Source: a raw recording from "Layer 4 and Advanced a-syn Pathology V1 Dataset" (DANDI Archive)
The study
Alpha-synuclein preformed fibrils, which seed Lewy-like aggregates, were injected into mouse primary visual cortex (V1). Neuronal calcium was then imaged in vivo, in layer 4 at 3-6 months after injection and in other mice at an advanced stage of pathology.

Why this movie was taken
It is one of many runs, visual stimulation or spontaneous, collected to follow V1 activity. This is a visual stimulation run (DG, read as drifting gratings) in a live Scnn1a-Cre:GCaMP8s mouse, 5 months after injection. Whether it received fibrils or was a control is not stated. Two-photon imaging of GCaMP8s, targeted mainly to layer 4 excitatory neurons; it brightens when they fire and does not label aggregates. Left: fluorescence. Right: dF/F of the same field against each pixel's 30th percentile, 0% (black) to +71% (white); fine speckle is noise, embossed edges are tissue motion. The clip is an excerpt (raw frames 436-1035 of 1500, 10 Hz), 4 averaged per frame, 0.4 s apart, 0-59.6 s, rigidly aligned and smoothed; brief events are blurred. Stimulus times and scale are not recorded; orientation may be rotated or mirrored.

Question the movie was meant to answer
Which labelled cells, if any, change in fluorescence during the visual stimulation run, when, where and how strongly?

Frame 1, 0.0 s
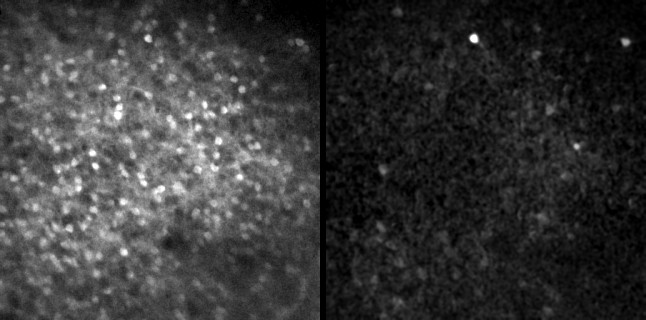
This field is a living patch of mouse V1, where several hundred small, tightly packed neurons, mainly layer 4 excitatory cells, carry GCaMP8s amid a haze of labelled dendrites and axons. Layer 4 is a main entry point for visual signals: thalamic axons excite these cells, local recurrent excitation amplifies the drive, and inhibition keeps firing sparse. Spikes open voltage-gated calcium channels, and GCaMP8s brightens as it binds the incoming calcium, then dims as calcium is cleared. Drifting gratings should recruit cells according to their preferred orientation and direction. The wider study asks whether seeded alpha-synuclein aggregation, which in other work affects presynaptic terminals and cell bodies, changes this activity; this mouse's treatment is not stated.

The population is mostly quiet now. Two cell bodies at the sparsely labelled margin stand far above baseline, so they have probably just fired a burst, while a scattering of others, including a few in the close-up, are only weakly raised. Many somata that are bright in raw fluorescence barely register in dF/F, so their brightness reflects indicator level or steady calcium rather than a current response. The neuropil shows no strong common rise, arguing against a field-wide volley, although whether a grating is on is unknown. The unlabelled dark gaps are probably blood vessels.

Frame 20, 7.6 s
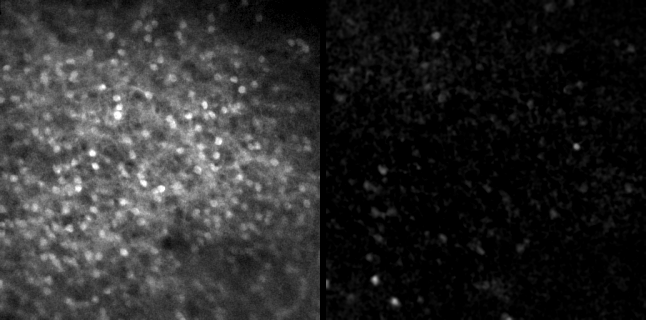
The active set turns over while the population stays sparse, as different neurons fire at different moments. The two strongly active cells at the sparsely labelled margin clear their calcium: one halves within 0.8 s and is near baseline by 2.4 s, while the other falls to 2.0 s, rises slightly again at 2.4-2.8 s and is weak by 4.0 s. GCaMP8s itself usually decays faster than this, so both cells probably kept firing at a falling rate, the second with a small extra burst.

On the opposite side of the field, one neuron is weakly raised by 1.2 s, peaks sharply at 2.8-3.2 s, and stays raised with a dip at 6.4 s, suggesting repeated bursts; a close neighbour joins it at 7.2 s. Another cell, a small one in the close-up, stays modestly raised throughout, consistent with sustained firing. The faint neuropil haze fluctuates without a lasting rise, so nothing indicates strong shared drive. Gratings may drive these cells, but without stimulus times spontaneous firing is equally possible.

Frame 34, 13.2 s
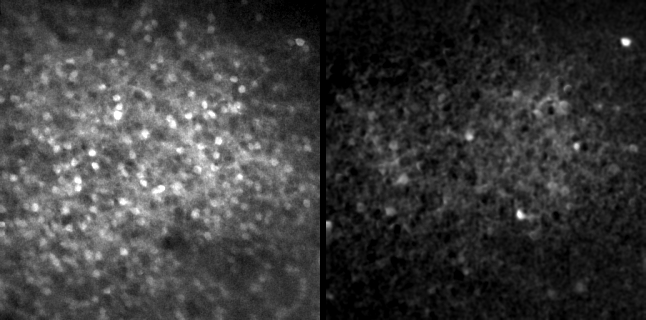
The local network now shifts from scattered single-cell firing to a broader, shared rise. The pair that was active at 7.6 s fades from 8.4 s and is close to baseline by 9.6-10.0 s, so their bursts have ended. A cell at the sparsely labelled margin, one of the two active at 0.0 s, jumps at 8.8 s, peaks at 9.2 s, weakens to 12.0 s and surges again at 13.2 s. A central neuron is bright at 11.2 s, nearly lost at 12.4 s and bright again at 13.2 s, as expected of separate bursts. Another neuron is weakly raised at 12.8 s and strong at 13.2 s, while the modestly raised cell persists.

At 13.2 s the neuropil also lifts across the densely labelled tissue, with many somata left as dark holes. Quiet somata gain only about as much light as the neuropil around them, although they are brighter at rest, so their relative rise is smaller. Calcium has therefore probably risen in many dendrites and axons while most cell bodies stay below strong firing, as a grating volley or an arousal change could produce. The tissue is displaced no more than one frame earlier, when there is no such lift, so sideways movement is an unlikely cause; a small focus shift is not excluded.

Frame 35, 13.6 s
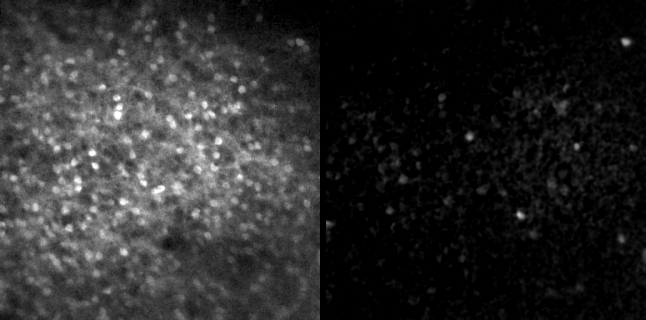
The shared rise collapses within 0.4 s, while the neurons that stood out remain active. The neuropil lift disappears across the dense tissue and the sparsely labelled margin alike, and the dark somatic holes go with it. In other mouse V1 recordings, jGCaMP8s signals halve in a median of about 0.14 s after a stimulus ends (PMC10060165), so a brief volley in dendrites and axons can clear between these two frames. V1 neuropil also fluctuates coherently over at least 200 µm in other work (PMC5519560). A short shared neuropil signal therefore fits both the spread and the speed of this event; nothing here shows what triggered it, and a transient focus change could still contribute.

The marginal neuron, the central neuron and the one that became strong at 13.2 s all stay well above baseline, so their somatic calcium signals look genuine. The first and last are about a third dimmer, consistent with calcium starting to clear after a burst, and the central neuron falls less relative to its surroundings. A few other somata stand out weakly, including one near the sparsely labelled edge, and may have fired a little.

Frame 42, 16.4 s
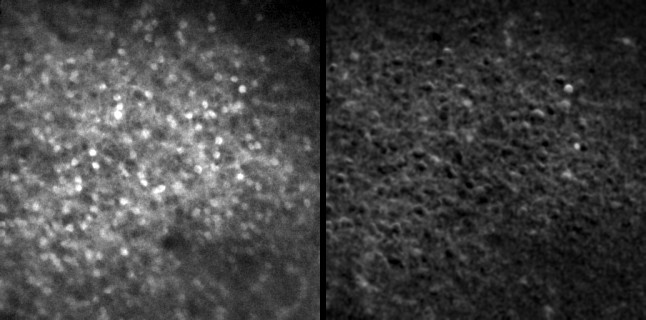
Individual neurons keep firing in separate bursts until a shared neuropil rise, accompanied by brain movement, partly masks the population. The neuron near the centre fades to 14.0 s, then surges to 15.2 s, its strongest signal of this interval and clear in raw fluorescence too, so it has probably fired a fresh burst. It dims through 15.6 and 16.0 s as calcium is cleared. The marginal neuron also rebounds at 14.8-15.2 s, while the active neuron below the centre declines steadily toward baseline, its burst apparently over. Another neuron, in the dense tissue toward the sparsely labelled margin, switches on at 14.4 s, sags by 15.6 s and brightens again at 16.0 s. Such differing time courses argue against one common drive to these cell bodies.

At 16.0-16.4 s embossed edges spread across the tissue, so the brain has moved, perhaps with the animal. The field also brightens as a whole by about a tenth, which sideways movement alone would not do, so dendritic and axonal calcium has probably risen at the same time, as a movement or arousal change could cause. The central and marginal cells fall smoothly from 15.2 s, as calcium clearance would predict, though movement blurs the last values. The re-brightened neuron and the persistently raised cell still stand out.

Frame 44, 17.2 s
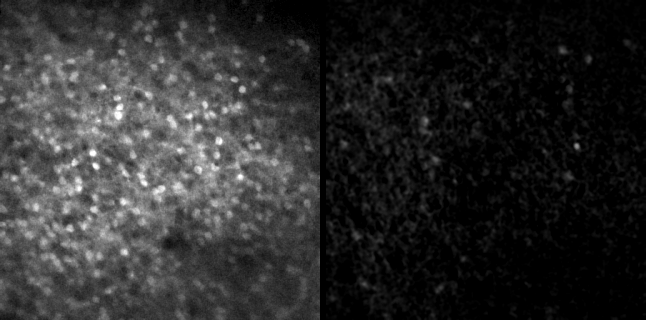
The population settles back to sparse activity as the shared neuropil rise clears and the brain returns to its usual position. The embossed edges fade by 16.8 s and are largely gone at 17.2 s, along with nearly all of the general lift. The lift falls over about 0.8 s, slow enough for calcium to clear from dendrites and axons, so its timing with the movement does not show that movement caused it. A faint haze remains in the densest tissue on the side away from the sparsely labelled margin.

The neuron that re-brightened near the sparsely labelled margin dims at 16.8 s and is close to baseline at 17.2 s, so its burst has probably ended and calcium is being cleared. The persistently raised small neuron holds through the movement and is now the clearest active cell, which argues for sustained or repeated firing. No central soma remains strongly raised, so the central neuron's earlier dimming was probably mostly calcium clearance. A few somata stay weakly raised, and another emerges at 17.2 s in the dense tissue, perhaps a small new response.

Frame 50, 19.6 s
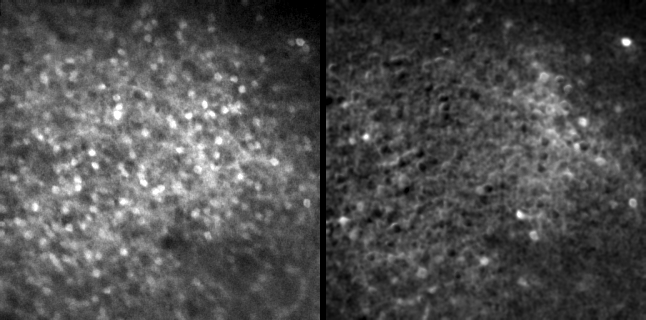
The population stays quiet until about 18.8 s, then many neurons and their processes become active almost together, with some brain movement. Through the quiet period the persistently raised small neuron remains the clearest active cell, and another at the sparsely labelled edge is weakly raised from 18.0 s, so sparse firing continues without strong common drive.

Fine embossed texture spreads at 19.2 s, and by 19.6 s the whole field is nearly a fifth brighter, its largest shared rise so far. One isolated neuron at the sparsely labelled margin, raised at 19.2 s, becomes the brightest cell at 19.6 s and stands out in raw fluorescence, so it has probably fired a burst. At least six other somata, scattered across the field, jump by about 20-60% above their surroundings at once, including the neuron below the centre that fired at 13.2 s. Quiet somata gain about as much light as the neuropil and appear as dark holes. Such a pattern fits a population volley, with calcium rising in dendrites and axons and a small subset of cell bodies firing, driven by a grating, arousal or spontaneous recurrent activity. The neuropil is strongest in a patch near the margin, perhaps local input; movement could distort individual amplitudes.

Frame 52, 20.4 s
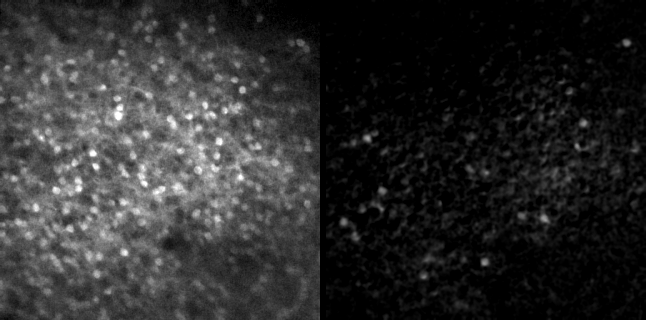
The population falls back toward sparse activity, but the neurons recruited at 19.6-20.0 s keep a calcium signal after most of the shared lift has gone. The neuropil patch near the sparsely labelled margin weakens by 20.0 s and leaves only a faint, patchy haze at 20.4 s. Loss over 0.4-0.8 s is compatible with calcium clearing from dendrites and axons, and the outlasting somatic signals make a shared neuronal event more likely than movement alone.

The isolated marginal neuron remains clearly raised at 20.4 s but has fallen by more than half, consistent with a burst followed by calcium clearance. Along the lower edge of the dense tissue, one neuron is strongest at 19.6 s and a close neighbour joins it at 20.0 s; by 20.4 s the first is weak and the second dimmer but still raised. Another neuron below them rises at 19.6 s, peaks at 20.0 s and declines. A cell on the opposite side of the field also stays raised from 19.6 s, so these cells fire at slightly different times within one event. Much of the field is near baseline at 20.4 s, and a few somata are crescent-shaped, so residual displacement may distort their exact sizes.

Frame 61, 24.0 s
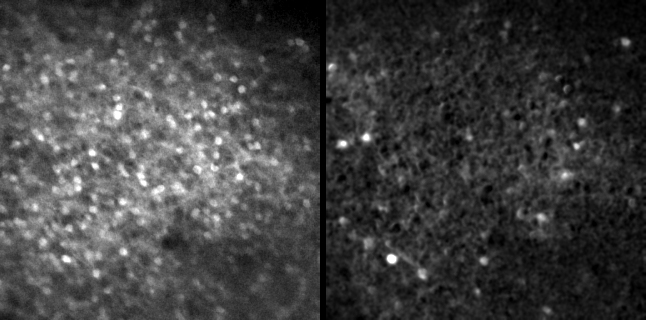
One neuron in the lower part of the dense tissue now gives the strongest response of this interval. It is weakly raised from 21.2 s, rises at 22.0 s, roughly doubles its fluorescence by 22.4 s, and stays there through 24.0 s. Its signal survives both quiet and displaced moments, so it is probably genuine. Without further spikes GCaMP8s would normally fade over this time, so the cell probably kept firing. Most others stay near baseline at 22.8 and 23.2 s, so this firing does not spread widely.

Two neighbouring somata on the same side of the field brighten at 24.0 s, probably with fresh bursts, since their rise is far larger than that of the tissue around them. One had been raised since the 19.6 s event, while the other joins at 22.4 s. The neuropil lifts everywhere at 24.0 s, and quiet somata become dark holes because they gain no more light than their surroundings, again fitting a brief shared rise in dendrites and axons. A thin process, probably a dendrite, also appears beside the strongly active neuron and runs toward a weaker neighbour. Calcium entry or refocusing could reveal it, and contact between the two cells is not shown.

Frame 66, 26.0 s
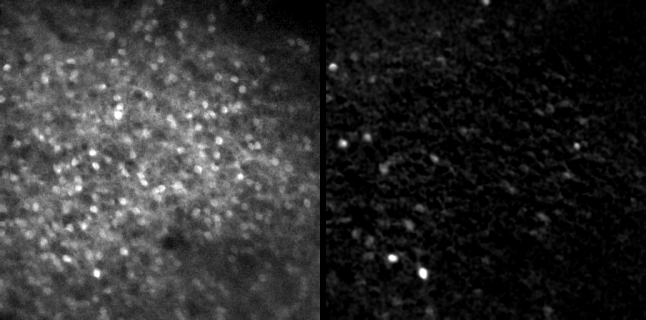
Firing now strengthens in a second neuron while the cell that dominated the last interval stays active. The weaker neighbour stays moderately raised through 25.2 s, then doubles its signal by 25.6 s and is the strongest cell at 26.0 s, bright in raw fluorescence too, so it has probably fired a fresh burst. The first neuron remains high but is somewhat weaker by 26.0 s, consistent with slowing firing. Their offset timing could reflect different inputs or tuning; it does not show that one drives the other.

The thin process between them stands out at 24.0 and 25.6 s, when the neuropil lifts and somata become dark holes, and is faint or lost otherwise, although both cells fire in between. It may be a dendrite sharing the brief calcium rise of the surrounding neuropil, or one brought into focus by a small shift; the frames do not decide. Of the two neighbouring somata, one mostly fades from 24.0 s as calcium clears, while the other sags and surges again at 25.6 s, its strongest response. After the 25.6 s lift collapses, a neuron at the field's edge remains bright, and another weak spot persists in the close-up, suggesting small local responses within an otherwise quiet population.

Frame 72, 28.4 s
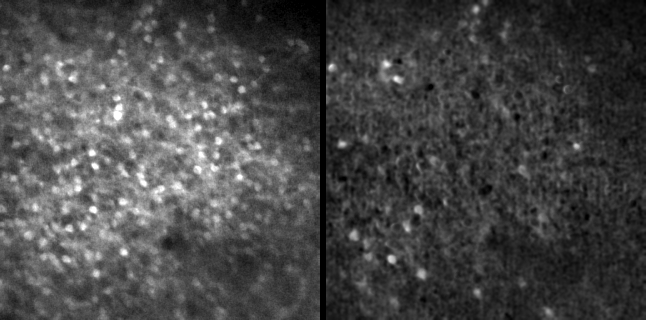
The two neurons that dominated the last interval stop their strong firing and clear their calcium, while a new pair becomes active elsewhere. The first fades from 26.4 s. The second stays bright through 26.8 s, then falls to a modest level by 27.6 s, so their bursts probably ended at different times, with some residual calcium or slow firing left. At 26.8 s a neuron near the sparsely labelled side peaks briefly as a ring, as expected if GCaMP8s is largely excluded from its nucleus. Another cell, near the first two, switches on at 27.6 s and fades by 28.4 s.

Across the dense tissue, two close somata rise together at 28.0 s, before the general lift, and are strongest at 28.4 s in raw fluorescence too. They have probably fired, perhaps from shared input. The lift at 28.4 s raises dendritic and axonal fluorescence across the whole field; quiet somata gain little more light than their surroundings and so appear as dark holes. A brief shared neuropil signal explains this without tissue displacement, although no other soma is clearly recruited with lasting activity. The persistently raised small neuron continues throughout.

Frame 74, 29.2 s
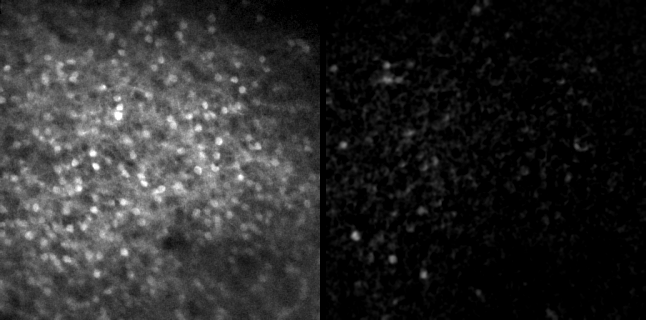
The population returns to sparse firing as the broad lift falls away within 0.8 s, leaving only a few somata with raised calcium. The neuropil dims in two steps, with dark somatic holes still present at 28.8 s and gone by 29.2 s, when most of the field is at or below baseline. A fall of this speed fits calcium clearing from dendrites and axons. The embossed edges at 28.8 s show that the tissue also shifts as the lift ends, so movement accompanies the event, perhaps because the animal moved.

The two close somata that rose at 28.0 s fade steadily, which fits a brief burst followed by calcium clearance, although the shift may exaggerate the drop. A third spot emerges beside them at 28.8 s and outlasts the lower one at 29.2 s. It could be a neighbouring soma firing slightly later, a process, or refocusing. Three separate neurons lower in the dense tissue dim but remain clear, so their calcium is probably genuine. Toward the sparsely labelled side, the persistently raised small neuron and the soma touching it form a crescent, more likely from this displacement than from a change in firing.

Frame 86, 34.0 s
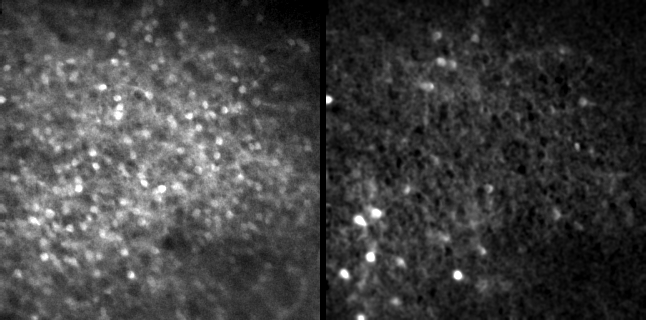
A local group of neurons in the lower dense tissue becomes strongly active together, after several seconds of sparse, staggered firing. At 30.8 s most of the population is at or below baseline, but a neighbouring pair in this region and one cell at the field's edge are raised. One of the pair stays moderately active while its neighbour fades. Two separate neurons then switch on at 32.0-32.4 s, one of which dims over the next second, and another cell in the lower tissue jumps at 32.8 s and is weaker by 34.0 s.

At 34.0 s the pair surges, two cells below them brighten sharply, a cell at the lower edge of the field switches on, and the lower neuron active since 32.4 s strengthens. At least ten somata rise in this single frame, the broadest joint onset so far, and the strongest roughly double their fluorescence, so fresh bursts from shared visual or recurrent input are likely. The neuropil lifts at the same moment, with quiet somata left as dark holes because they gain no more light than the haze around them. The two signals together look like one population event, with synaptic and dendritic calcium spread widely and strong spiking confined mainly to this local group.

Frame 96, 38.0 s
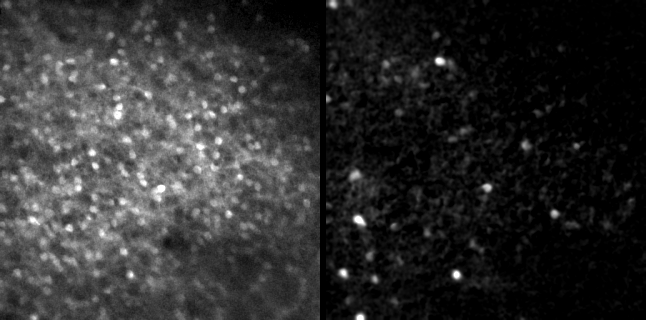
The neurons that surged together at 34.0 s now separate, so their firing outlasts the shared lift to different degrees. The neuropil lift drops by 34.4 s. One member of the pair, one of the two cells below it, the lower neuron and a cell at the field's lower edge stay bright to 38.0 s, long enough to suggest continued firing rather than slow GCaMP8s decay. The other member of the pair has already dimmed sharply by 34.8 s, and the second cell below fades steadily over about 4 s, as a burst tapering off would. The common onset at 34.0 s with such different endings suggests a shared input met by different local drive.

Far from this group, the neuron that had switched on at 32.0 s and dimmed becomes strong again from 34.8 s and persists; its neighbour joins by 36.0 s, peaks at 36.8 s and fades. The neuropil stays raised for about 2 s from 35.6 s, with a further peak at 37.6 s, when a central neuron switches on and a few others rise. Embossed edges in some of these frames show movement too. By 38.0 s the haze has gone and most of the population is near baseline, but the central neuron and several scattered cells stay raised.

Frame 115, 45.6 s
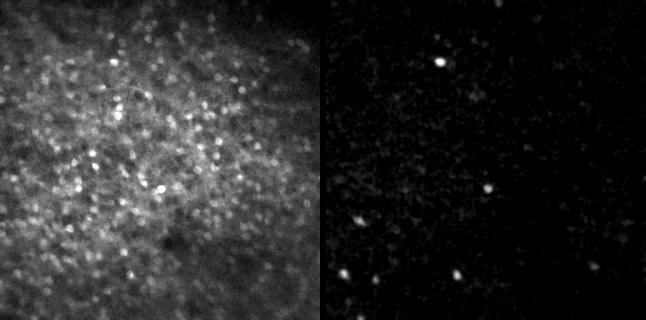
The network stays sparse, with a few neurons firing in repeated, staggered bursts while most of the population rests near baseline. The central neuron that switched on at 37.6-38.0 s fades by 40.4 s, flares at 40.8-41.6 s, dims by 44.4 s and fires again at 45.2 s. The neuron far from the lower group dips, rebounds at 39.6 s, fades to 44.0 s, then surges at 45.2-45.6 s in raw fluorescence too, so fresh spikes probably reloaded its calcium. Repeated grating presentations could produce such recurrence, but so could spontaneous bursting.

In the lower dense tissue, one neuron dips at 40.4 s and rebounds by 41.2 s, a weaker one peaks at 41.6 s, and another recovers only by 44.4 s, suggesting different tuning or inputs. A higher member and the field-edge cell mostly decline, as if their firing is tapering. The small neuron that had stayed raised since 0.0 s weakens unevenly and disappears by about 42 s, while the soma touching it stays sharp, so its long-lasting firing has probably ended, although a local focus change is possible. Brief neuropil lifts recur at 40.8, 44.0 and 45.2 s, the last two with embossed edges, so shared drive and movement continue around these separate bursts.

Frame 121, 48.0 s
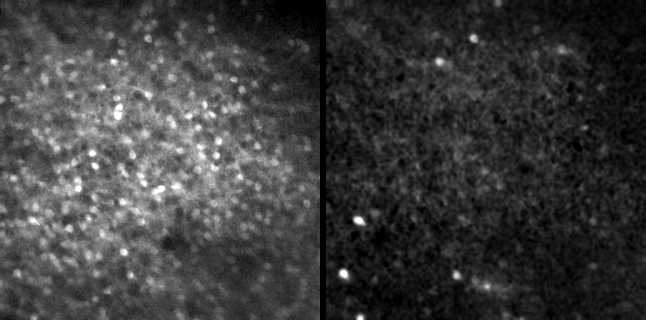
Established neurons keep firing while the central one goes quiet and an earlier one returns. The central neuron fades from 45.6 s and is barely raised by 48.0 s, as expected when a burst ends and calcium clears. The neuron far from the lower group stays strong to 46.8 s, then declines, so its fresh burst is probably tapering. Near it, at the sparsely labelled edge, one of the two neurons that were bright at 0.0 s switches on again at 46.4 s, sags, and brightens at 48.0 s; it remains visible in the quiet moment at 47.2 s, so its response is probably genuine. In the lower group, two neurons and the field-edge cell stay bright or regain strength, while another is weaker.

The neuropil lifts at 46.4 s, vanishes by 47.2 s and returns by 48.0 s. The tissue is unusually steady at 48.0 s, so this second rise is better explained by shared calcium in dendrites and axons than by displacement. An elongated patch at the lower sparsely labelled margin appears with both lifts. At 48.0 s its bright centre rises about three times as far as the haze around it, so an active cell or process is likely there, though its shape does not show which.

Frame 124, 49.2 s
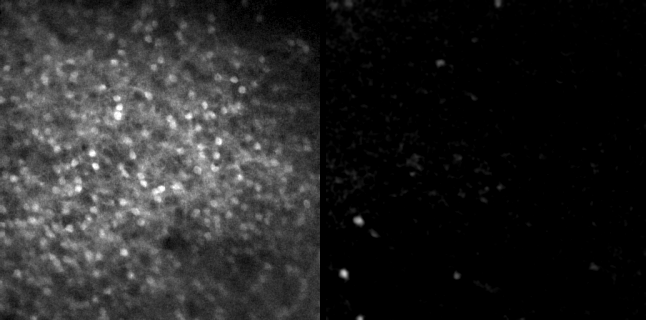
The population sinks into one of its quietest moments, leaving only a few neurons clearly raised. The neuropil lift falls in steps over 1.2 s, most of it in the first 0.4 s, and by 49.2 s most of the tissue is at or below baseline. The tissue stays unusually steady throughout, so calcium clearing from dendrites and axons explains this fall better than displacement. The dip below baseline is expected in quiet moments, because baseline is set by each site's own activity during the clip.

The two strongest lower neurons stay well above this dip, so they probably keep firing or still hold substantial calcium, and the field-edge cell is falling but still raised. The recently activated neuron at the sparsely labelled edge fades almost completely, as a finished burst would, while its neighbour declines more slowly and remains raised. The elongated patch and its bright centre roughly halve at each step and leave a faint thin trace. They outlast most of the haze, which favours calcium clearing from an active cell or process over refocusing. No strong new response appears.

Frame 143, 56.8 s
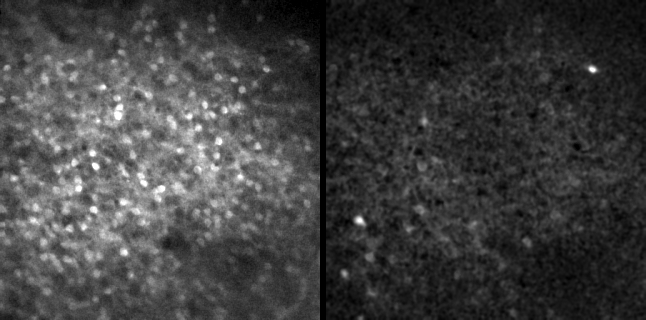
The long quiet spell ends in a broad rise, while a few neurons keep their own firing patterns. From 49.2 to 54.4 s most of the population stays near baseline apart from a weak lift near 52 s. The two strongest lower neurons remain high, and their calcium repeatedly falls and climbs again, with clear peaks near 52.4-52.8 s, so they are firing fresh bursts rather than clearing calcium slowly. A third lower neuron flares briefly at 52.4 s. The first two then diverge: one stays bright, while the other is weaker by 55.6 s and dimmer still at 56.8 s, so its firing has probably slowed. The field-edge cell also fades.

At 56.8 s an isolated neuron at the sparsely labelled margin jumps from near baseline to about double its fluorescence, consistent with a fresh burst, and several lower and central somata rise weakly with it. The neuropil lifts almost uniformly, even in sparsely labelled tissue. The tissue is among its steadiest of the clip in this frame, and quiet somata gain only as much light as the neuropil. Shared dendritic and axonal calcium, from a grating, arousal or spontaneous volley, is therefore the best explanation; a focus shift is unlikely.

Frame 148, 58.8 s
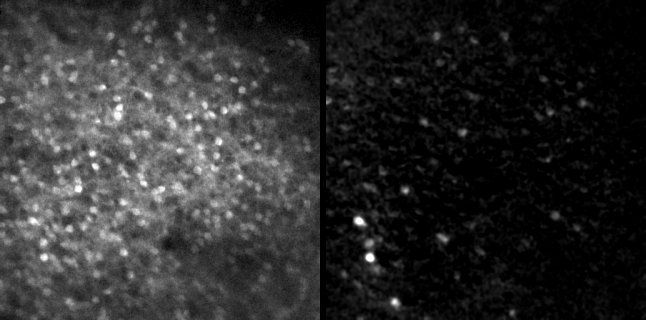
Firing moves from the isolated marginal neuron into the lower dense tissue. The marginal cell peaks at 57.2 s, dims at 58.0 s and is near baseline by 58.8 s, as expected when a burst ends and calcium clears. Beside the persistently strong lower neuron, which keeps its signal, a second soma is weakly raised to 57.6 s and surges at 58.0 s, with a fainter neighbour. It is one of the cells that surged at 34.0 s. A third, lower down, begins to rise at 58.0 s and becomes strong by 58.4-58.8 s; it is the neuron that led activity here at about 3 s. These cells stay bright after the background falls, so they have probably fired fresh bursts, perhaps from partly shared visual or recurrent input. Several central somata also stay weakly raised.

The 56.8 s neuropil lift has largely cleared by 57.2 s, before embossed edges spread at 57.6 s, so that movement did not cause it. The renewed lift at 58.0 s vanishes within 0.4 s, as fast GCaMP8s signals can, and comes with several somatic onsets that outlast it. This again fits a brief population event, with movement alongside.

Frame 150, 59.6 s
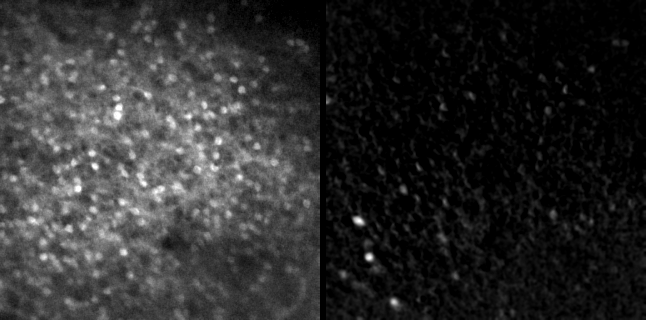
The lower group carries the last clear activity of the clip, while weakly raised cells elsewhere sink toward baseline. The three strong lower neurons all remain well above baseline but are somewhat dimmer by 59.6 s, in raw fluorescence too, which fits calcium clearing as their firing slows. Their faint neighbour nearly disappears. In the close-up, two modestly raised central somata fade by 59.2 s, before the tissue visibly distorts, so their small calcium rises have probably ended; a third holds until then and is weaker at 59.6 s. The embossed edges and crescent-shaped somata at 59.6 s indicate renewed displacement, which may exaggerate these final drops.

Over the whole excerpt, a small minority of neurons fire strongly, in staggered and sometimes sustained or repeated bursts. The brief broad lifts are best read as shared dendritic and axonal calcium, sometimes accompanied by movement, and at 19.6, 34.0, 56.8 and 58.0 s several somata join them. Without stimulus times or treatment, neither grating tuning nor an effect of alpha-synuclein can be inferred.

